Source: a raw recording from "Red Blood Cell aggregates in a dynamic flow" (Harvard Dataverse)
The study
The authors developed an automatic method to detect red blood cell aggregates in microfluidic flow and sort them by size. Human red blood cells in autologous plasma are sheared by a co-flowing stream. The collection covers two samples, three hematocrits (5, 10, 15%) and five flow rates (5 to 35 µL/hr), one recording each; sample and temperature are confounded.

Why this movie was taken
It is one condition of that series: sample #11, 5% hematocrit, 37 °C, 20 µL/hr, listed shear rate 11.1/s (listed shear rates do not always follow nominal flow rate). It is one of five plain greyscale recordings without the authors' detection overlay. Transmitted light, 20X, no stain. The two dark horizontal bands are the channel walls; entraining fluid is above, blood below. Flow is right to left (inferred from the images). 60 frames, 0.125 s apart as listed, 0 to 7.4 s, subsampled from 160 frames/s; about 0.54 µm/pixel, cropped and downsized 2x. Cells move more than their own diameter between frames, so individuals may not be trackable. Motionless specks are probably dirt. Time since flow onset is unknown; no stimulus is recorded.

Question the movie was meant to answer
How are red blood cells grouped, in what sizes, and where in the channel, under this flow condition?

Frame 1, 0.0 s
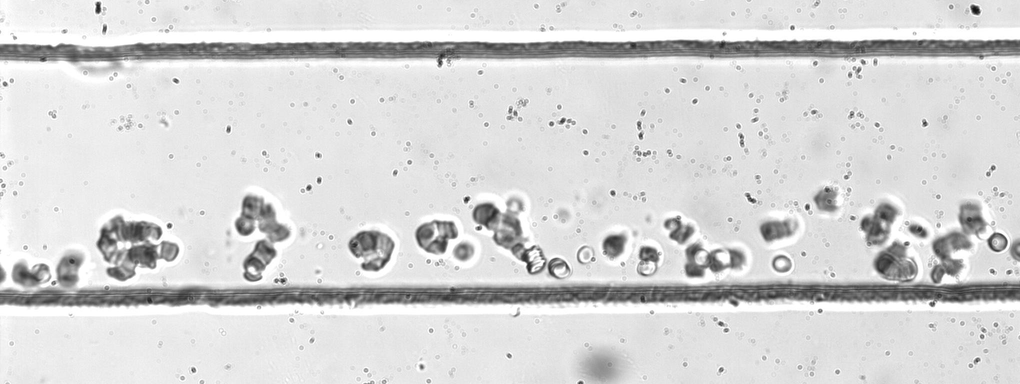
Human red blood cells suspended in their own plasma are carried along one side of a microchannel, while a co-flowing stream on the other side drags on the blood layer and shears it. Each cell is a flexible biconcave disc. In slow flow, plasma proteins, above all fibrinogen, are known to draw discs together face to face into rouleaux, by bridging or depletion. The bonding is reversible: shear pulls stacks apart, but gentle shear also brings cells into contact. The recording asks which group sizes this balance leaves at low hematocrit and a listed 11.1/s.

Here the blood is already well aggregated. Most cells sit in groups, from short rouleaux to branched clumps, with only a few lone discs and wide plasma gaps between them. In the close-up, a large aggregate, probably a dozen or more cells, is built of stacks whose parallel banding marks discs packed face to face, joined side by side around small plasma pockets. The cells keep to the blood-side part of the channel, leaving the entraining stream essentially free of them. The many tiny specks also lie outside the walls, so they are probably dirt rather than platelets. One frame cannot show whether aggregates are growing, breaking or simply passing through.

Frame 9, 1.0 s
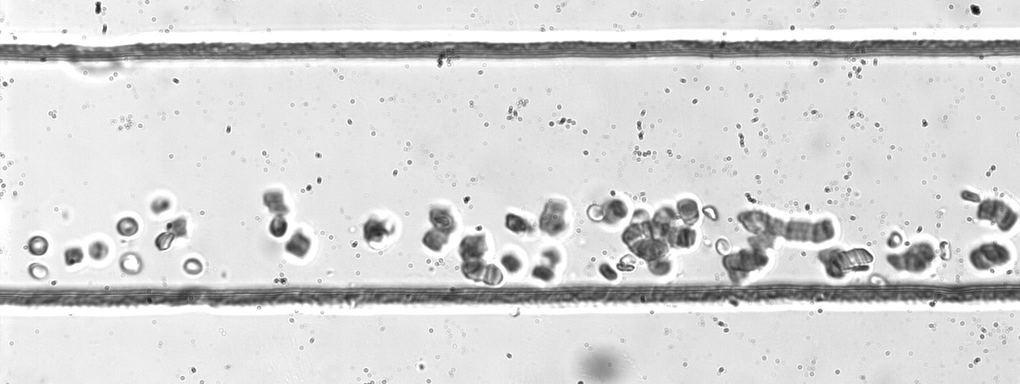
Plasma drag carries the aggregates downstream, and the shear within the blood layer makes neighbours travel at different speeds. A lone disc skimming the blood-side wall advances only about 16 µm per frame, little more than a third as far as the rouleaux farther in, a difference that can both bring groups together and pull on their bonds. Depth matters too: from 0.0 to 0.5 s a sharply focused short stack near the wall covers about 50 µm per frame and slides past the blurrier group it seemed joined to, so cells near mid-depth of this roughly 60 µm deep channel (PMC6053157) probably outrun those near its floor or ceiling. Two compact clumps separate at 0.0 s appear to close up by about 0.4 s as the trailing one gains; this may be a collision, but overlap at different depths could look the same, so lasting adhesion is unproven.

By 1.0 s the mix passing through has changed. Lone discs and short stacks lead, followed by a large branched clump and a long, straight rouleau lying along the flow, its banding still regular. Stacks this long evidently survive this shear, probably through extensive face-to-face contact. The change mostly reflects new cells arriving, so it does not show net growth or breakup. The entraining stream remains essentially cell-free.

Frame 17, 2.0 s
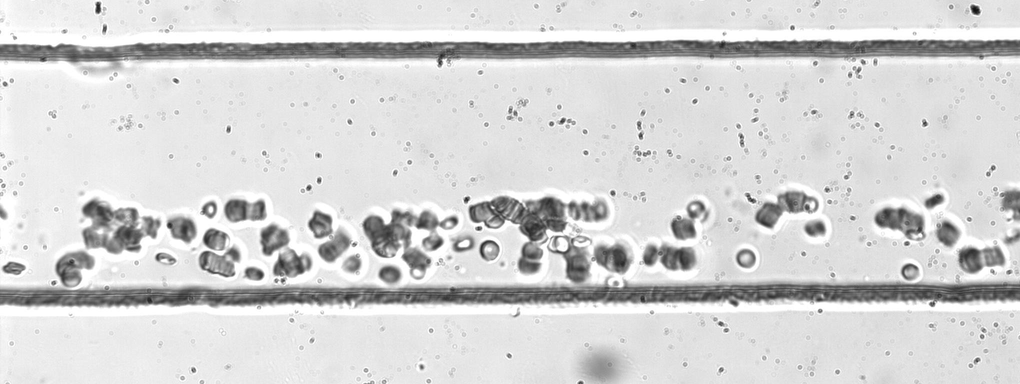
The blood layer is speeding up while its shear turns aggregates and slides them past one another, yet many stacks hold together. The blurrier groups along its inner side, which covered about 37 µm per frame during the first second, cover about 55 µm by 2.0 s, so inflow is probably rising. A sharply focused short rouleau near the blood-side wall keeps its regular banding from 1.0 to about 1.5 s while it turns through nearly half a revolution, so its face-to-face bonds withstand the rotation. The long rouleau farther in shows stacks branching from its side by 1.1 s. It is thus probably part of a branched network rather than a simple rod, although stacks crossing at different depths could look similar.

By 2.0 s a more crowded stretch of blood has arrived. Its largest group lies along the flow beside the cell-free stream and looks longer than when it entered around 1.5 s. The extra length is probably not stretching: a sharply focused pair of stacks that entered just behind covers about 75 µm per frame against about 46 µm for the group, and now lies over its leading end, most likely at another depth. Clean breakup is not evident, and lone discs still travel among the clumps.

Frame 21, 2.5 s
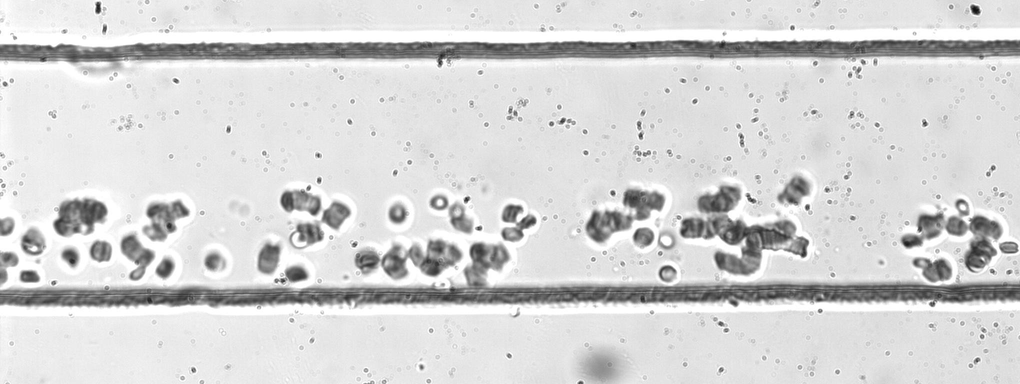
Shear is now both parting groups and bringing others together. The sharply focused stack that lay over the leading end of the largest group at 2.0 s runs clear ahead of the straight, blurrier one, with plasma opening between them by 2.3 s. It covers nearly 80 µm per frame against about 55 µm, so the two were probably only overlapping at different depths. The trailing part seems to divide into two clumps between 2.4 and 2.5 s, perhaps where side contacts failed, but sliding apart at different depths would look the same.

The straight stack moves nearly twice as fast as the wall-side row it overtook, and the focused stack faster still; that row stays a loose train. Upstream, a long inner rouleau catches a curved stack nearer the wall, and by 2.5 s they touch in projection. Adhesion is unproven, but such encounters could rebuild aggregates. The curved stack keeps its bend, and a nearby lone disc stays single throughout.

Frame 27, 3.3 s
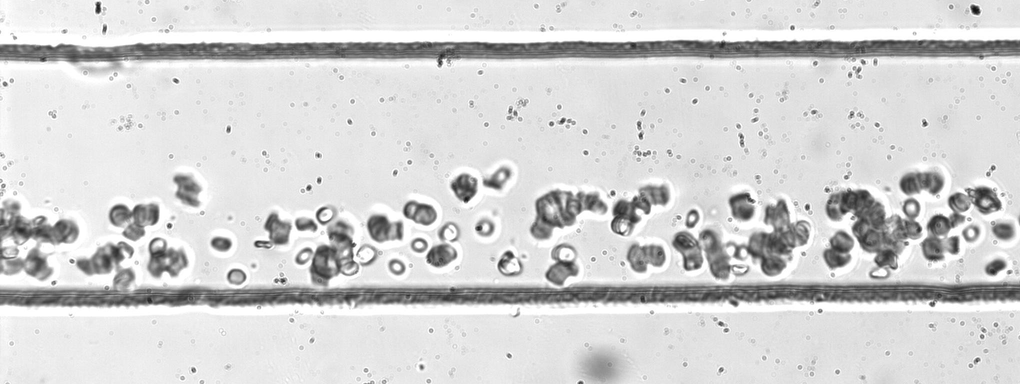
The flow is now testing which contacts are adhesive. The long inner rouleau that touched the curved stack at 2.5 s slides on past it, and by 2.9 s plasma separates the rouleau from the stacks behind it. That contact therefore seems to have been a passing encounter or an overlap in depth, while the face-to-face bonds within the rouleau keep its banding intact. The rouleau instead closes on another inner clump by 2.6 s, and together they overrun the slower wall-side row, crowding into one large group by about 2.8 to 3.0 s. Whether these cells truly bind is unclear before they leave downstream.

The flow itself is still accelerating: blurred groups near the wall, which covered about 21 µm per frame at 2 s, now cover about 32 µm. Behind them comes a denser and somewhat wider stretch of blood, mixing lone discs, pairs and short stacks with large clumps, as expected if blood inflow is rising. The biggest clump at 3.3 s, with an arched stack and side branches, was already grouped as it entered, so the local rise in size reflects uneven supply, not growth in view. The entraining stream stays cell-free.

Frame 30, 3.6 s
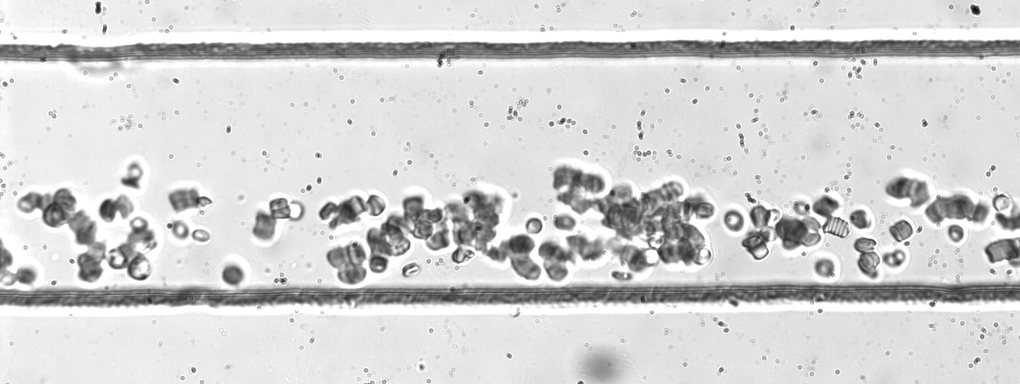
Shear is crowding large clumps together while also drawing them out along the flow. The arched, branched clump from 3.3 s packs into a rounded mass around small plasma pockets by 3.5 s. By 3.6 s its inner part seems to have run ahead toward a group downstream, while two short stacks near the blood-side wall trail behind. These stacks were probably slower cells overlapping or weakly touching the clump, so its compact size at 3.5 s may overstate how many cells were bonded. True detachment of side contacts is the other possibility.

Just upstream, clumps still parted by plasma at 3.5 s crowd into an even larger branched group by 3.6 s. Faster inner stacks catching slower ones could produce this, giving fresh surfaces a chance to adhere, but stacking in depth looks the same. Banding persists in several of its rouleaux, so face-to-face bonds appear to outlast the rearrangement. Lone discs and a sharply striped short stack follow separately.

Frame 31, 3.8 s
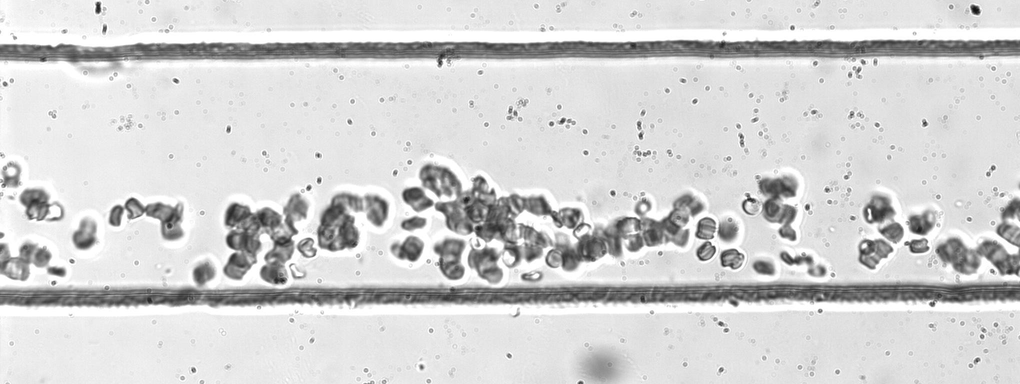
The large aggregates are rearranging as shear redistributes the gaps between them. The leading group, continuous in projection at 3.6 s, now seems to be two: an open cluster of short stacks around a plasma pocket, and a compact clump with a bent, still-banded arm. The clear plasma between them suggests that their link was a weak side contact or only overlap in depth.

The larger group behind keeps its irregular core, but cells that followed it separately now form a nearly continuous train at its trailing end. Unequal speeds probably closed those gaps, but one frame interval cannot show that the new contacts adhere. The train makes the group look much longer without requiring its rouleaux to stretch. A short stack with a small cell at its trailing end travels on downstream apparently intact, and a few lone discs remain unattached beside the clumps, so proximity alone does not guarantee capture.

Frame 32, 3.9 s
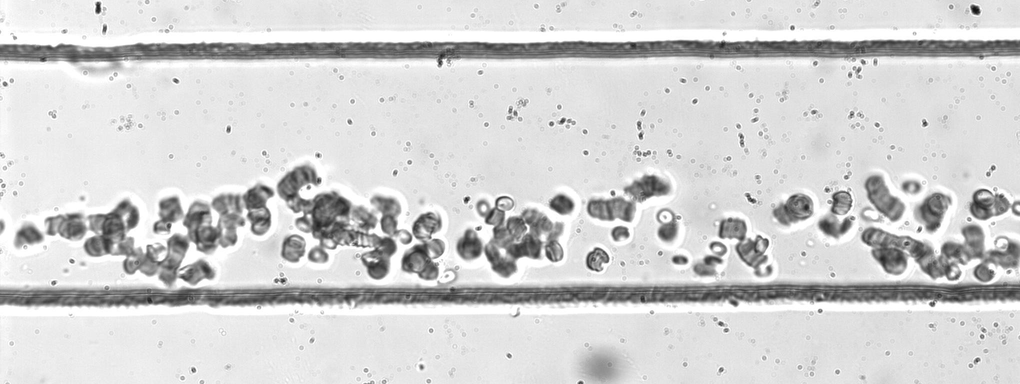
Shear is now pulling the large groups into a slant, with their inner cells running ahead of their wall-side cells. The open cluster around a plasma pocket at 3.8 s no longer holds that shape. Its inner stacks seem to have moved downstream, while its lower stacks lag near the blood-side wall, probably because the fluid there is slower. The compact clump behind appears to have drawn level with those laggards, closing the plasma gap between the two groups in projection. This suggests that the side contacts in the open cluster yielded, though the large jump between frames makes the matching tentative.

The nearly continuous train behind the larger group has probably bunched into a separate clump, with plasma opening ahead of it. The closeness I noted at 3.8 s therefore did not hold there. At the inner edge of the larger group, a curved stack keeps its banding, again suggesting that face-to-face bonds outlast looser side contacts. Short stacks and lone discs follow.

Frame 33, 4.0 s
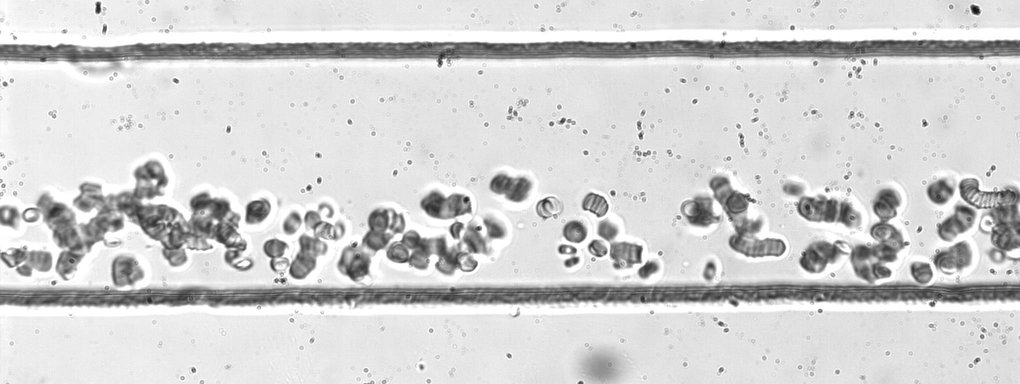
Fast inner rouleaux are separating from each other while overtaking the slower cells nearer the blood-side wall. The two inner stacks that touched behind the large groups at 3.9 s probably reappear as two stacks of similar size with clear plasma between them, so that contact was likely weak or only an overlap in depth. Both now ride above a loose clump of short stacks and discs, most likely the one that was ahead of them. They approach it by differential speed, with no sign yet of binding.

The large leading aggregate stays crowded, its inner-edge stack jutting toward the cell-free stream, and appears continuous with the group ahead. A small cluster hugging the wall stands apart below it, probably a laggard left in slower fluid.

Upstream, a curved rouleau enters with crisp banding, already assembled. Lone discs and short stacks still occupy the gaps, so collisions are redistributing cells without evident net growth.

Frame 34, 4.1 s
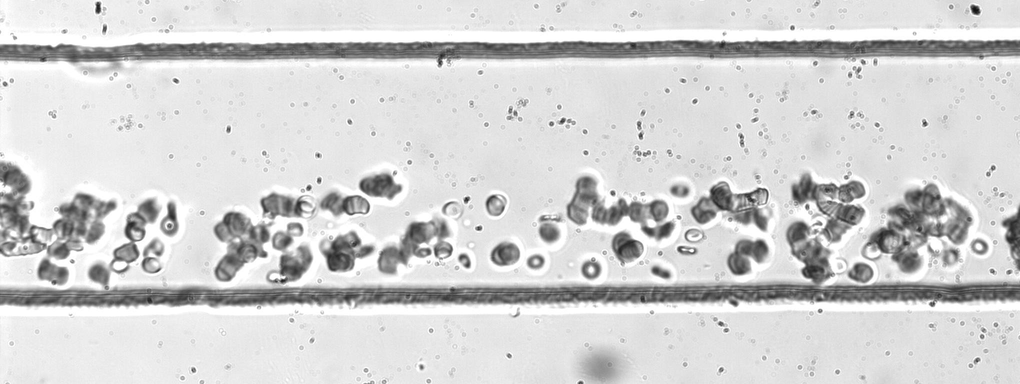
Differential drag is now spreading the crowded blood back into smaller groups. The inner-edge stack of the leading aggregate, recognisable by its arch around a plasma pocket, travels almost twice as far in this interval as the best match for the small wall-hugging cluster, which supports its being a laggard in slower fluid. The aggregate's trailing part still reaches the arched part through a thin chain of cells in projection, so some side contacts may be holding under tension before the group leaves view.

Behind it, the loose clump beneath the two inner rouleaux seems to have opened into several short stacks and small clumps separated by plasma. Its cells were therefore probably weakly bound or only overlapping, and the passing rouleaux did not capture them as one mass. Upstream, the crisp curved rouleau has run ahead about 135 µm, nearly twice as far as the inner-edge stack, and keeps its bend and banding while crossing blurrier cells. It probably rides near mid-depth, where flow is fastest. A different branched clump has entered behind it, with banded stacks folded into a hairpin at its inner side. Lone discs, face-on and edge-on, persist between groups.

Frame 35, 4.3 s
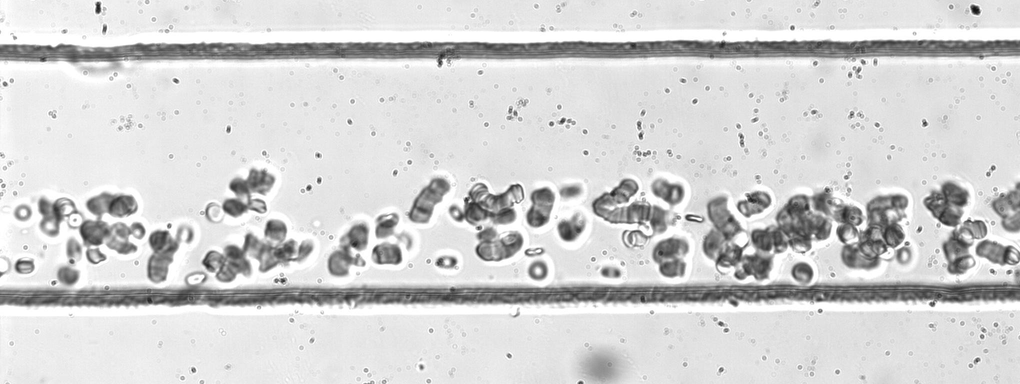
Shear is carrying the large aggregates over slower cells at the blood-side wall without sweeping those cells up. The best match for a dark lone disc, just ahead of the large compact clump at 4.1 s, now lies beneath that clump, still single with plasma around it. Two smaller wall-side discs probably advanced similarly, by about half as much as the clump. That difference across the layer is roughly consistent with the listed 11.1/s.

The sharply focused stacks travel much faster still. The curved rouleau, now a U, again covers about 130 µm, roughly 1 mm/s, and the banded hairpin runs out ahead of its branched group, covering about 115 µm against about 70 µm for the clump. Similar focused cells moved only about 0.6 mm/s at 1.4 s, so the blood is now near its fastest and the hairpin was probably overlapping its group rather than bound to it.

The overtaking has narrowed the plasma gap between the compact clump and the branched group ahead, so they form a crowded train in projection, though adhesion remains unproven. Farther downstream, a tilted short rouleau now stands free beside the cell-free stream. It is probably the leading stack of the inner row at 4.1 s, whose link to the cells behind was weak or only an overlap.

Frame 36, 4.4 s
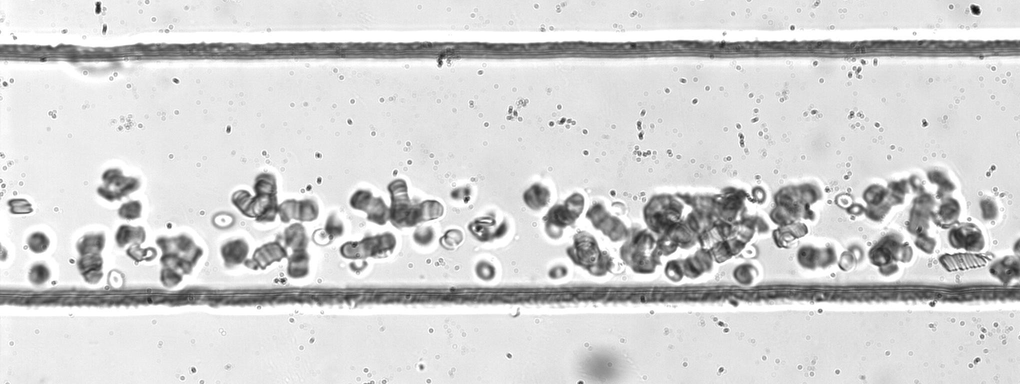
The fast inner aggregates are piling up over slower cells, so what were two large clumps with a plasma gap between them now read as one crowded mass. The compact clump and the one trailing it probably closed up along the flow, packing irregularly around small plasma pockets. Crisp banding in the mass's lower trailing side suggests that intact rouleaux are crowded together rather than a new structure having formed. Overlap in depth could account for much of the apparent merger, so binding remains unproven.

Below, the lone wall-side disc is still single, now under the rear of the mass, having advanced about as far as two other discs downstream along the wall. A short row of cells beside it is probably the wall-side clump that was ahead of it, being overtaken by the mass.

Downstream, the fast U-shaped rouleau has probably folded into a tighter V and the hairpin seems to have opened toward a right angle, both still banded, so bonded discs let a stack flex; overlapping cells make the second match tentative. Upstream, a sharply banded rouleau of several discs enters near the blood-side wall, lying along the flow and evidently already assembled.

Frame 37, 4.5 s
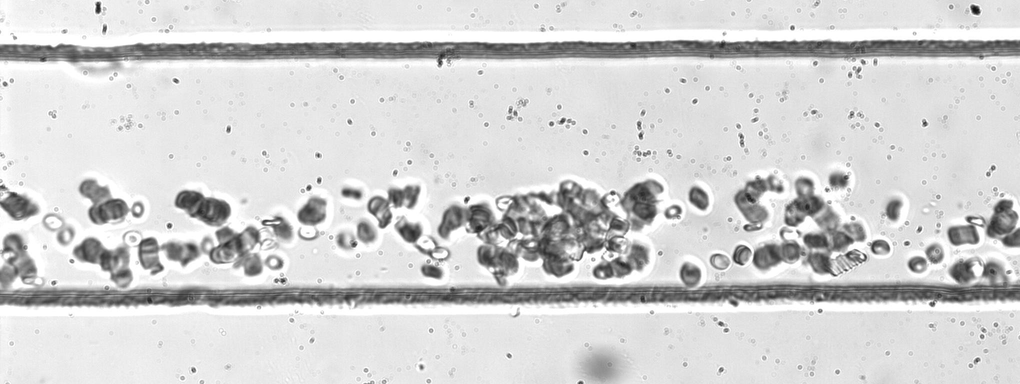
The fast inner aggregates have now overrun the slow cells at the blood-side wall without collecting all of them. The lone wall-side disc under the rear of the crowded mass at 4.4 s has its best match just behind the mass, still single and ringed by plasma. Passing close therefore did not capture it, perhaps because the encounter was too brief or at another depth.

The short wall-side row advances only about half as far as the mass, yet keeps its order of cells, so its own bonds probably hold while the mass slides past. The mass looks larger because it now overlaps a slower clump ahead and the clump behind has closed up in projection, which does not show that either has bound.

The striped rouleau upstream keeps its banding as it leans and reaches the edge of a branched group. It covers about 65 µm, twice as far as the lone disc, although it is nearly as close to the wall, so it probably rides nearer mid-depth in faster fluid.

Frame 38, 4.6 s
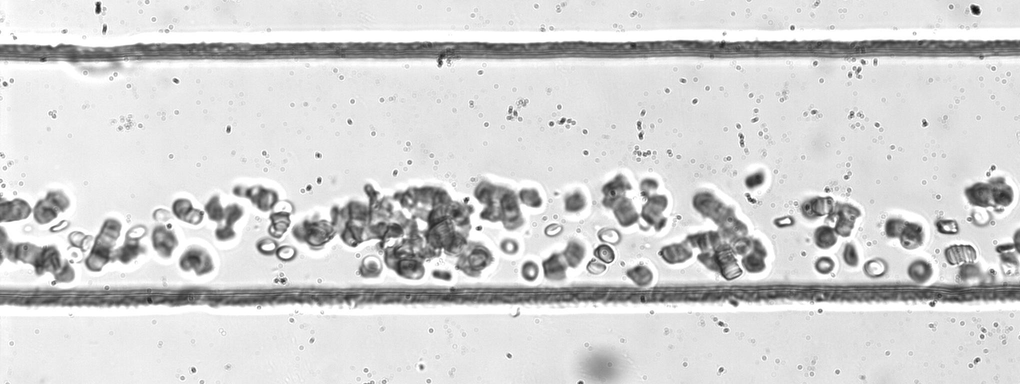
Shear is now shedding slower cells from the crowded mass, whose size at 4.5 s was partly overlap. The paired short stacks at its lower trailing side best match the two now alone near the blood-side wall. They have advanced about half as far as the mass but still touch each other, so the mass seems to have slid past them without binding them. Nearer the cell-free stream, the dark trailing clump has separated from the mass by a strip of plasma. Both moved at nearly the same speed, so here a weak side contact may have failed, or they merely overlapped in depth.

The core stays packed around small plasma pockets, probably the better-bonded part. Upstream, the striped rouleau has turned more upright while travelling with the branched group and keeps its banding. Its face-to-face bonds withstand the turn, but whether it is attached to the group or only carried alongside remains uncertain.

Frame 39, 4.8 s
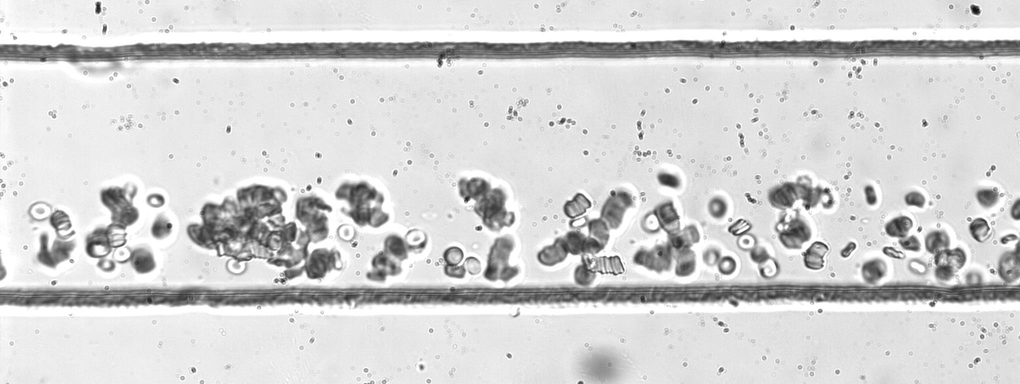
The crowded mass keeps shedding cells in view, as its core runs ahead of looser material. A short stack from its lower trailing edge, with a nearby disc, best matches the clump now left behind near the blood-side wall. That clump moved only slightly more than half as far as the core, so it was probably overlapping or weakly side-bonded. The dark inner clump has also fallen farther back. A narrow plasma cleft now partly divides a stack at the mass's trailing side from the core, perhaps another side contact yielding.

Upstream, the striped rouleau that stood nearly upright beside its branched group is most likely the one now lying along the flow, because faster inner fluid tips its inner end downstream. It has turned through about half a revolution since 4.4 s, in less than 0.4 s, somewhat quicker than the tumbling rouleau near the wall at 1.0 to 1.5 s, as expected if the faster flow has raised the shear. Its banding persists, so its face-to-face bonds survive. It still touches the group, whose other stacks now splay outward, but attachment remains unproven. Mostly single discs and small clusters follow.

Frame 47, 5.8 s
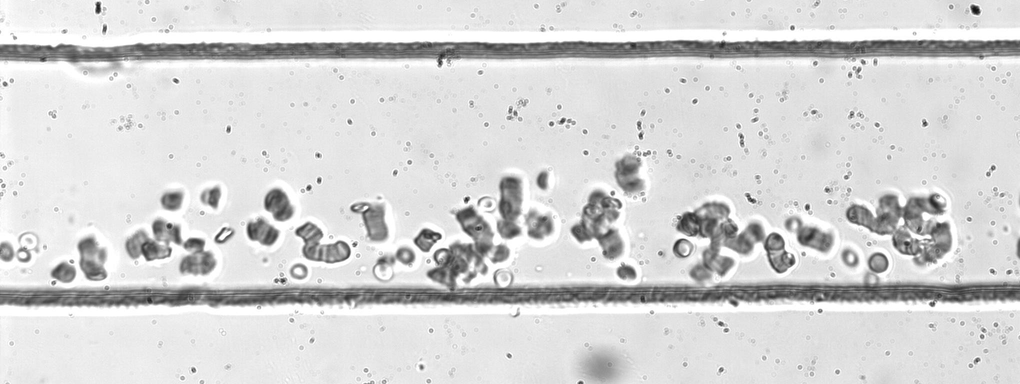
The inner edge of the blood layer is now swapping partners with the slow cells near the wall, while the supply shifts to smaller groups. The crowded mass has left view, and downstream it is replaced mostly by lone discs, pairs and short stacks. A large arched, branched group follows, already assembled.

From 5.6 to 5.8 s, a loose clump near the blood-side wall seems to lose the stack touching its leading side, which runs ahead, while an upright rouleau from behind draws level with it. The clump advances only about two thirds as far, so these contacts look like passing encounters, though matches are tentative.

That rouleau apparently stays upright from 5.3 s, and a small stack nearer the entraining stream advances only slightly farther per frame. Both are blurred and probably ride near the channel floor or ceiling, where speed changes mostly with depth. A stack lying across the flow there would roll about its own axis instead of tipping downstream, which could explain why it stays upright while focused rouleaux tumble. The striped rouleau still touched its group at 4.9 s, then became untraceable.

